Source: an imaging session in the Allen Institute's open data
# Moving dots set a mouse's pace, and its VIP cells answer differently in four visual areas

Nobody asked this mouse to do anything. It stood head-fixed on a running disc, unrewarded, while fields of dots drifted across a screen. Yet when the dots moved toward its nose, it usually sped up within about a fifth of a second, and it was still doing so fifty minutes later.

That makes the session a natural test of a familiar idea about VIP interneurons, the inhibitory cells that express vasoactive intestinal peptide. They are known to become active when a mouse runs, and are often pictured as carrying one arousal signal to the whole visual cortex. If that were all they did, they should everywhere prefer the motion that makes the mouse run. Only in one area did they clearly do so. In another they preferred the opposite motion. The cells of primary visual cortex held a further surprise: their responses grew when a stimulus was repeated and halved after two seconds of near darkness.

## The circuit and the experiment

Other work has established that VIP cells mainly inhibit somatostatin interneurons, which inhibit the excitatory pyramidal cells. Active VIP cells can therefore release pyramidal cells from inhibition. Somatostatin cells inhibit VIP cells in return, so the two populations compete. Strong, large patterns favour the somatostatin side, while faint or small ones favour the VIP side (Dipoppa and colleagues, Neuron, 2018; Millman and colleagues, eLife, 2020). Only VIP cells were recorded here, so every statement below about their partners is an inference.

The mouse was a five-month-old female from the Allen Institute's OpenScope programme, with a calcium indicator in its VIP cells. Four areas were imaged together, each at two depths between 147 and 278 µm. There were 112 distinct cells with clear signals: 29 in primary visual cortex (V1), 40 in the anteromedial area (AM), 22 in the anterolateral area (AL) and 21 in the rostrolateral area (RL).

The mouse first saw small gratings that mapped receptive fields, then two minutes each of full-screen gratings, grey and black. Then came 51 minutes of bright dots on a dark ground, in 2,024 one-second trials separated by half a second. A trial held a wide field of dots, a small central patch, or both moving in different directions. All the dots, 60% of them or none shared a direction, a property called coherence. "Front-to-back" is the flow an eye sees during forward travel; the direction names assume the rig's usual geometry.

Activity is given as percent change in fluorescence (ΔF/F), and a response is the rise from just before the stimulus. Dot fields, which brought light as well as motion, excited 99 of the 112 cells and suppressed four. Each area reached half its peak within about a quarter of a second.

## 1. Wide-field motion controls running speed

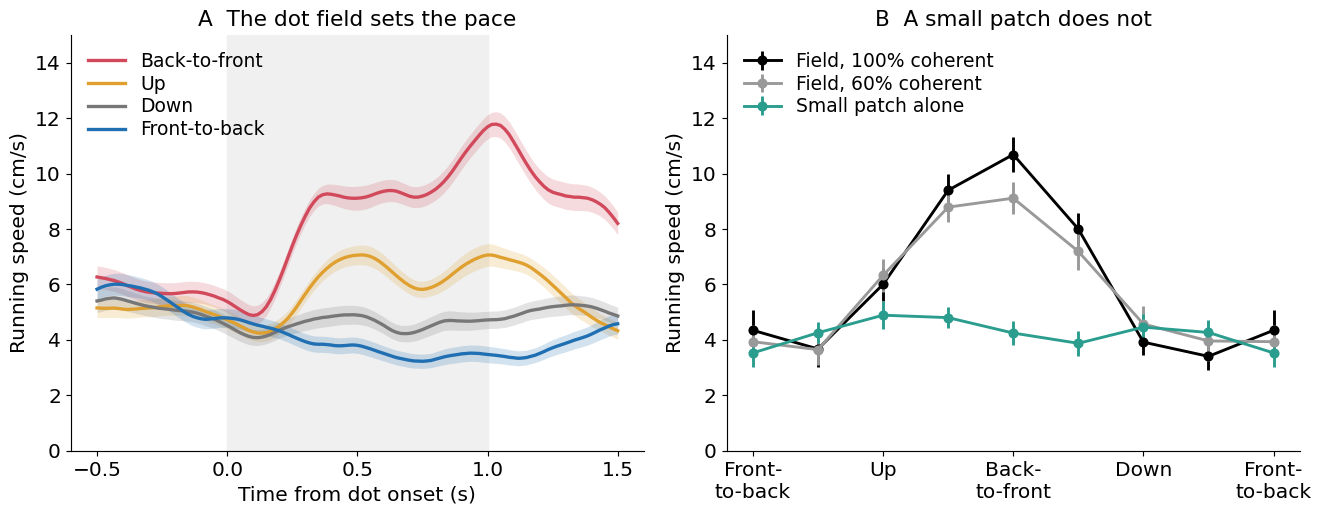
During fully coherent back-to-front motion the mouse ran at 9.9 cm/s, against 3.5 cm/s during front-to-back motion, from similar starting speeds. Upward and downward motion fell between. Across these four directions, direction alone explained 43% of the trial-to-trial variance in speed. From a standstill, the mouse set off on about half of the trials with no field, on 10 of 28 with front-to-back dots, and on all 23 with back-to-front dots.

The behaviour looks like a reflex. It began after about 0.2 s, remained strong at 60% coherence, and did not habituate: the two speeds were 9.8 and 4.2 cm/s in the first quarter of the dot trials, and 9.1 and 3.1 in the last. The small patch had no detectable directional effect, alone or inside a field. The eye also shifted slightly, in opposite directions for opposite horizontal motions.

The likely explanation is a stabilising, or optomotor, response. A world sliding forward tells an animal that it is slipping backward, and stepping forward would cancel the slip. An attempt to turn with the dots might also spin the disc. Either way, the response need not involve cortex. It does mean that any neuron sensitive to running can appear tuned to direction.

## 2. RL prefers the direction that AM and the legs do not

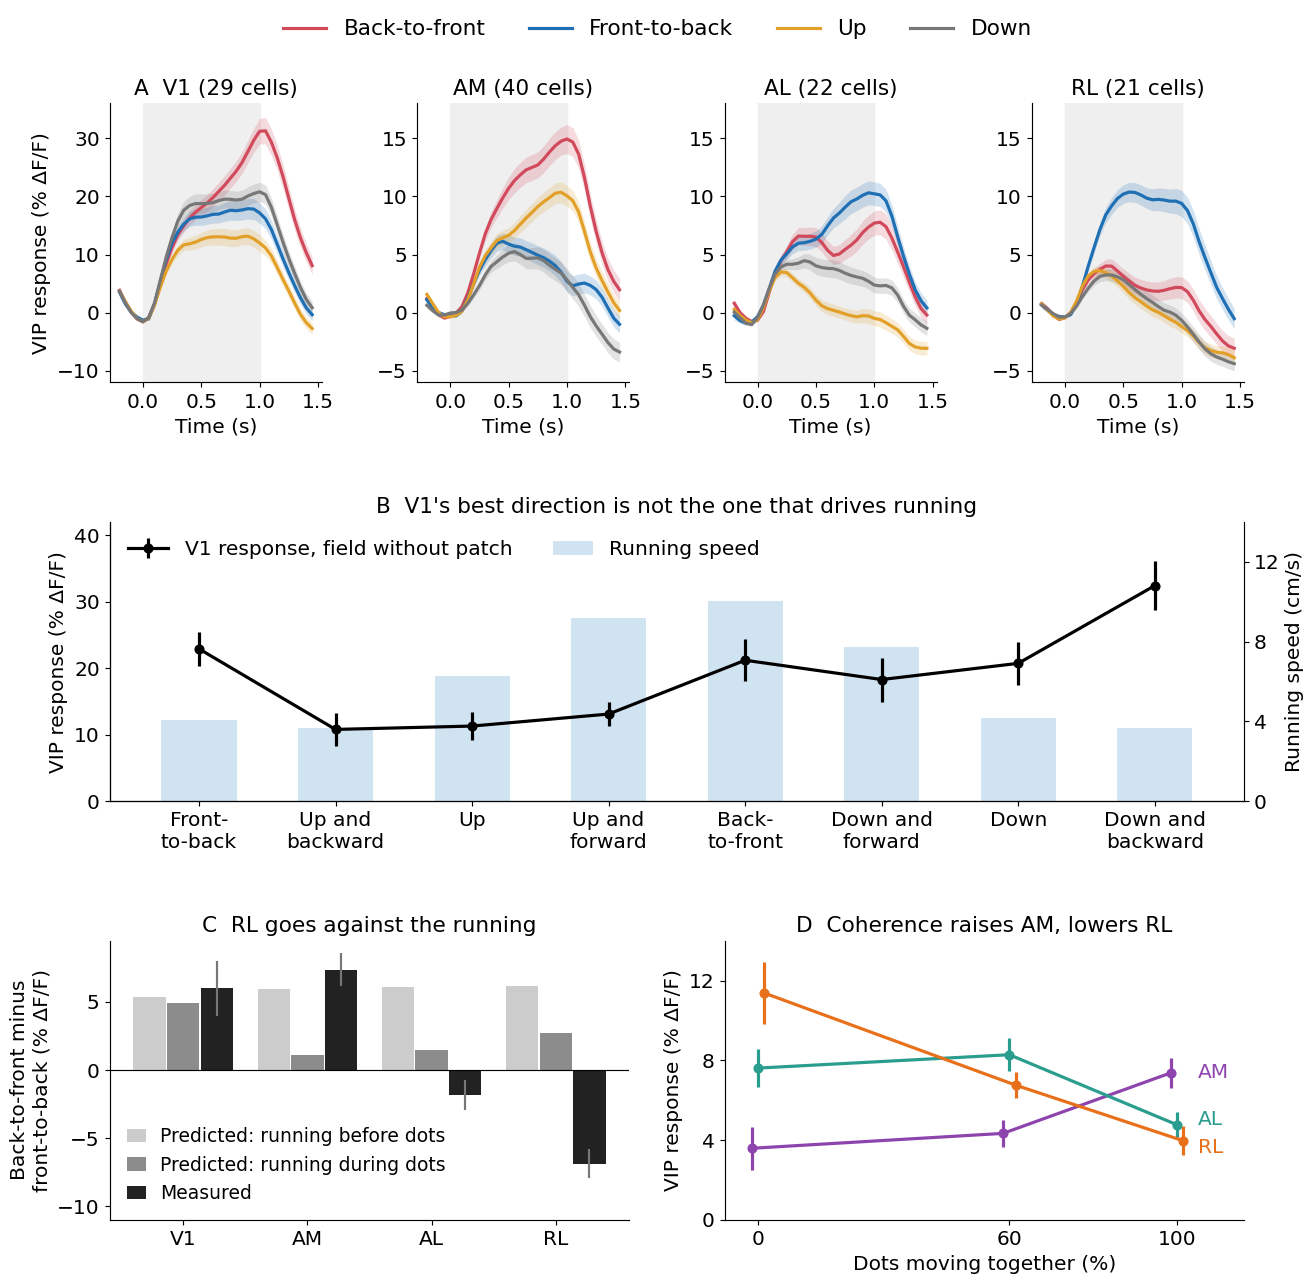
Among the four main directions, 95 of the 112 cells had a preference even after allowing for running, and neighbours tended to agree (panel A). In AM, 23 of 34 tuned cells preferred back-to-front motion, and the area responded with 11.9% to that direction against 4.6% to its reverse. In RL, 13 of 18 tuned cells preferred front-to-back motion, which gave 9.3% against 2.6%. AL favoured both horizontal directions and barely responded to upward motion. These preferences were stable. Of 87 cells tuned in the first half of the dot trials, 71 kept the same best direction in the second half. That is 82%, where pairing different cells at random gives 35%.

V1 responded strongly to all four, most of all to back-to-front. But fields without a patch also moved diagonally, and there V1's best direction was down and backward (panel B). It gave 32%, against 21% for back-to-front, although the mouse ran at only 3.6 cm/s against 10. Of 18 V1 cells tuned on these trials, 12 preferred it. This lies next to the front-to-back preference that Millman and colleagues found with faint gratings.

How much of the horizontal bias is just running? Before the dots began, running raised VIP activity similarly in all four areas. That relationship predicts an advantage of 5 to 6 percentage points for back-to-front motion everywhere (panel C). During the dots it held in V1 but weakened elsewhere, predicting only 1 to 3 points. V1 showed 6.0, and its advantage was no longer reliable among trials of similar speed, so running may explain it. AM showed 7.3, and its preference survived intact at similar speeds, 13.3% against 4.2%. AM may see the direction itself, or follow a motor command that the disc reports imperfectly.

RL went 6.8 points the wrong way, and at similar speeds its preference sharpened to 14.5% against 1.8%. Pupil size and eye position did not account for it. RL is known to receive a stream from direction-selective retinal cells that biases it toward fast front-to-back motion (Rasmussen and colleagues, Nature Communications, 2020). Its VIP cells plausibly inherit that bias by pooling their excitatory neighbours. However, each area was sampled at one site, and the RL cells looked toward the front of the screen. The contrast could reflect position in the visual field as well as area.

## 3. Coherent motion mostly takes activity away from RL

One might expect a direction-selective population to respond better as more dots move together. AM did: averaged over directions, its response rose from 3.5% with incoherent dots to 4.2% at partial coherence and 7.2% at full coherence (panel D above). With a patch present, that last step was less than half as large. RL did the reverse, falling from 11.3% to 6.7% to 3.9%. AL also dropped at full coherence, and V1 showed no reliable change. Mean running speed was about 6 cm/s at all three levels.

Individual cells were mixed but leaned the same ways. Ten RL cells responded more to partial than to full coherence, and three the reverse. In AM the counts were four and thirteen.

RL's front-to-back preference was absent at 60% coherence, where all four main directions gave between 6.5% and 9.3%. At full coherence, three of them collapsed to below 3% and only front-to-back survived. Uniform motion might recruit somatostatin cells, which quiet VIP cells unless those have strong excitation for that direction. But no inhibition is required: a jumbled field probably always contains some front-to-back motion, and a little may be enough to drive these cells. Consistent with that, the three weak directions left RL, on average, no less active than it was with no field.

## 4. V1 cells build up with repetition

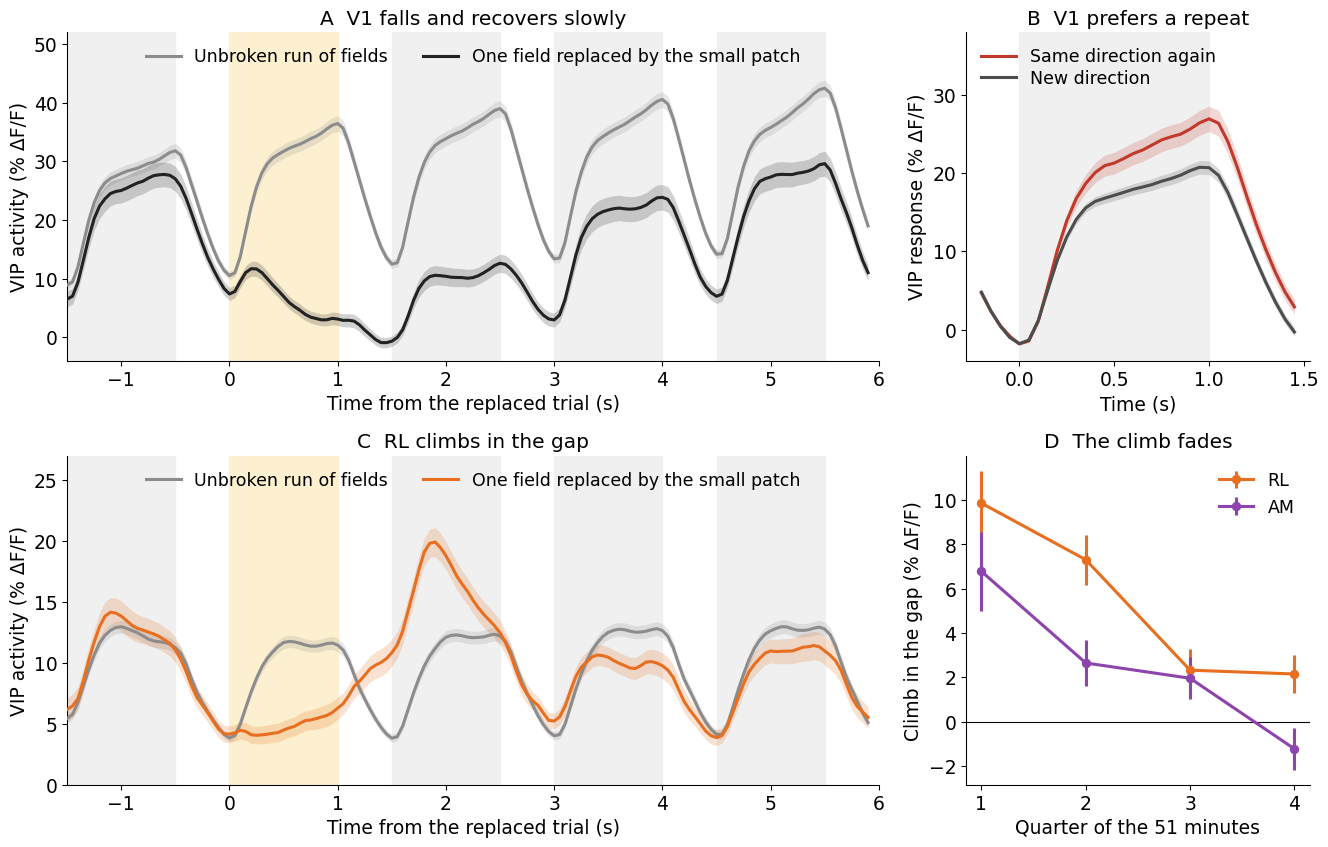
Sensory responses usually shrink with repetition and recover after a rest. VIP cells in V1 did the opposite. On one trial in five the small patch appeared alone, leaving the screen nearly dark for two seconds. The next field evoked a response of only 10.2%, against 20.9% after three or more fields in a row (panel A). The drop was reliable in 22 of the 29 cells, and AL showed a milder one. Successive fields then gave V1 responses of 10%, 16%, 18% and 20%. The response thus recovered in about six seconds, though the activity between fields kept rising for more than ten seconds.

The mouse was not idling after the break. It ran slightly faster, 6.8 against 6.0 cm/s, and the drop was equally large in both halves of the session. About 60% of the effect remained when running and starting fluorescence were both taken into account, so the indicator's weaker sensitivity at low calcium is unlikely to be the whole cause.

Part of the build-up was specific to direction (panel B). When a field repeated the previous field's direction, V1 responded with 22.8%, against 18.0% after a change. Of the 29 cells, 27 leaned this way, though only five did so reliably on their own. AL showed the same effect, 8.4% against 6.1%, and AM showed none. On this timescale, these VIP cells were not novelty detectors.

One guess covers both effects. V1 VIP cells are known to prefer weak stimuli, and adaptation makes a stimulus effectively weaker. A repeated direction arrives through adapted inputs, recruits less somatostatin inhibition, and lets VIP cells rise. After a dark gap the inputs have recovered and the pupil is about 50% wider, so the same dots strike harder and inhibition wins. Slowly accumulating excitation is an alternative, and the patch itself may leave some suppression behind. One observation sits badly with the guess: the very first field, after two minutes of black, evoked a large response.

## 5. AM and RL fill the gap, mostly early in the session

The same break that lowered V1 raised two other areas. While the wide field was missing, activity climbed in 14 of 21 RL cells and 17 of 40 AM cells, but in only four AL cells and no V1 cell. Running speed was nearly flat during the climb. When the field returned, RL peaked briefly above its usual level and then fell back (panel C above).

VIP cells are known to ramp up when an expected, familiar image is omitted (Garrett and colleagues, eLife, 2020), and it is tempting to call this an expectation signal. But an expectation learned during the session should grow, and this climb shrank (panel D). In RL it fell from 9.9% in the first quarter to 2.2% in the last. In AM it fell from 6.8% to about zero. The cells were not simply fading from view, because their responses to fields grew, from under 2% in the first five minutes to 6 or 7% afterwards.

The climb may instead be a rebound from visual suppression that wears off, or a reaction to sudden darkness that habituates. In keeping with the latter, RL was the only area whose VIP cells were more active on the black screen than on the grey one.

## 6. Large gratings silence V1 cells, even when the mouse walks

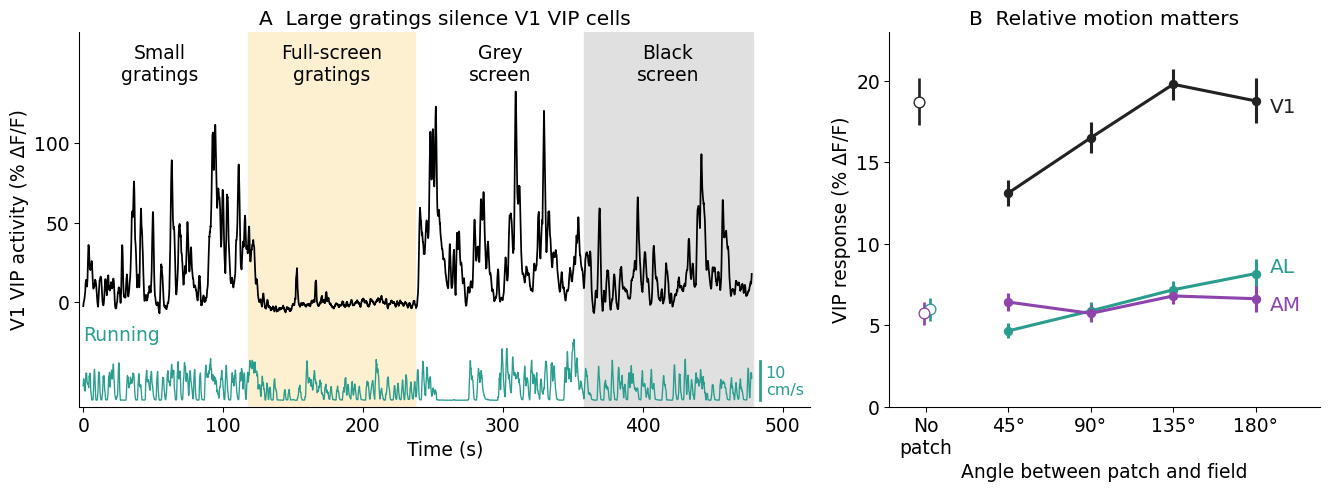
Full-screen, high-contrast gratings suppressed 49 cells trial by trial and excited only one. Such suppression is well known. Almost all of the 49 lay outside V1, whose cells had little activity left to lose (panel A). Within seconds the V1 population went nearly flat and stayed so for two minutes, including the brief gaps between gratings. It sprang back when the gratings stopped.

Walking could not break through. At 2 to 6 cm/s, V1 activity averaged 41% on the grey screen, 24% during the small gratings, and zero during the large ones. Under the same large gratings AL and RL gained only about 3 points from walking, but AM still rose from about zero at rest to 15%.

The running signal thus still reached the visual cortex, but V1's VIP cells no longer expressed it. Strong local inhibition, probably from somatostatin cells, could hold them too far below threshold for that input to matter. The gratings came in a single block, and the silence was not unique to them. Some fifteen seconds into the dots, all four areas fell equally quiet for about a minute, even during walking.

## 7. V1 cells compare a patch with its background

The V1 cells were well placed to see the central patch. Of 22 with a measurable receptive field, 12 peaked within 15° of the screen's centre, against 6 of 62 in the other areas. With the patch embedded in a field, V1 activity identified which of four diagonal directions it took on 45% of held-out trials, where chance is 25%. The other areas were at chance.

V1 cells also cared about the angle between patch and field (panel B above). They responded with 13.1% when the two differed by 45° and 19.8% when they differed by 135°. Both sets of trials contained exactly the same patch and field directions, differently paired, and the mouse ran equally fast in them. The effect was reliable in 13 of 29 cells, and 27 leaned the same way. AL showed a similar proportional rise, RL a smaller one, and AM none.

This could help a moving object stand out, by relieving inhibition where local motion opposes the background. But a uniform field with no patch gave 18.7%, about as much as opposed motion. So V1 VIP cells do not simply signal conflict. The data are equally well described as suppression by a patch moving almost with its background. The patch also has an edge that the uniform field lacks, which complicates that comparison.

## 8. Much of the shared fluctuation is local

The classical arousal signal was present. Before the dots began, 95 of the 112 cells tracked running positively and only one negatively, although typical correlations were modest, 0.15 to 0.25. During the dots the pupil mostly followed light, narrowing by about 15% with each field. Its remaining variation correlated only weakly with each area's activity, at about 0.2.

On repeats of the same stimulus, the activity of two cells in one area fluctuated together with a mean correlation of 0.28, against 0.17 for cells in different areas. Allowing for running, pupil, recent stimuli and slow drift left 0.23 and 0.12. Within an area, this remainder fell from 0.30 for cells less than 75 µm apart to 0.19 beyond 250 µm. Shared local excitation, patchy neuromodulation or coupling between VIP cells could each produce this. Unmeasured movements and stray fluorescence may add to it.

## What this one mouse suggests

In this animal, a common running signal reached VIP cells in all four areas, and local visual conditions shaped what became of it. It was outweighed by a preference for front-to-back motion in RL and for down-and-backward motion in V1, and it vanished from V1 under large gratings.

Several results point the same way: VIP cells were more active for repeated than for fresh motion in V1, for jumbled than for uniform motion in RL, and for a blank screen than for a strong grating. That fits the proposal that they raise cortical gain when the input is weak. Other results do not. AM preferred coherent motion, and V1 cells were far more active during a wide, bright field (27%) than during the small patch alone (5%). Whether these differences hold across mice, and whether pyramidal cells are really released at these moments, cannot be settled by this session.

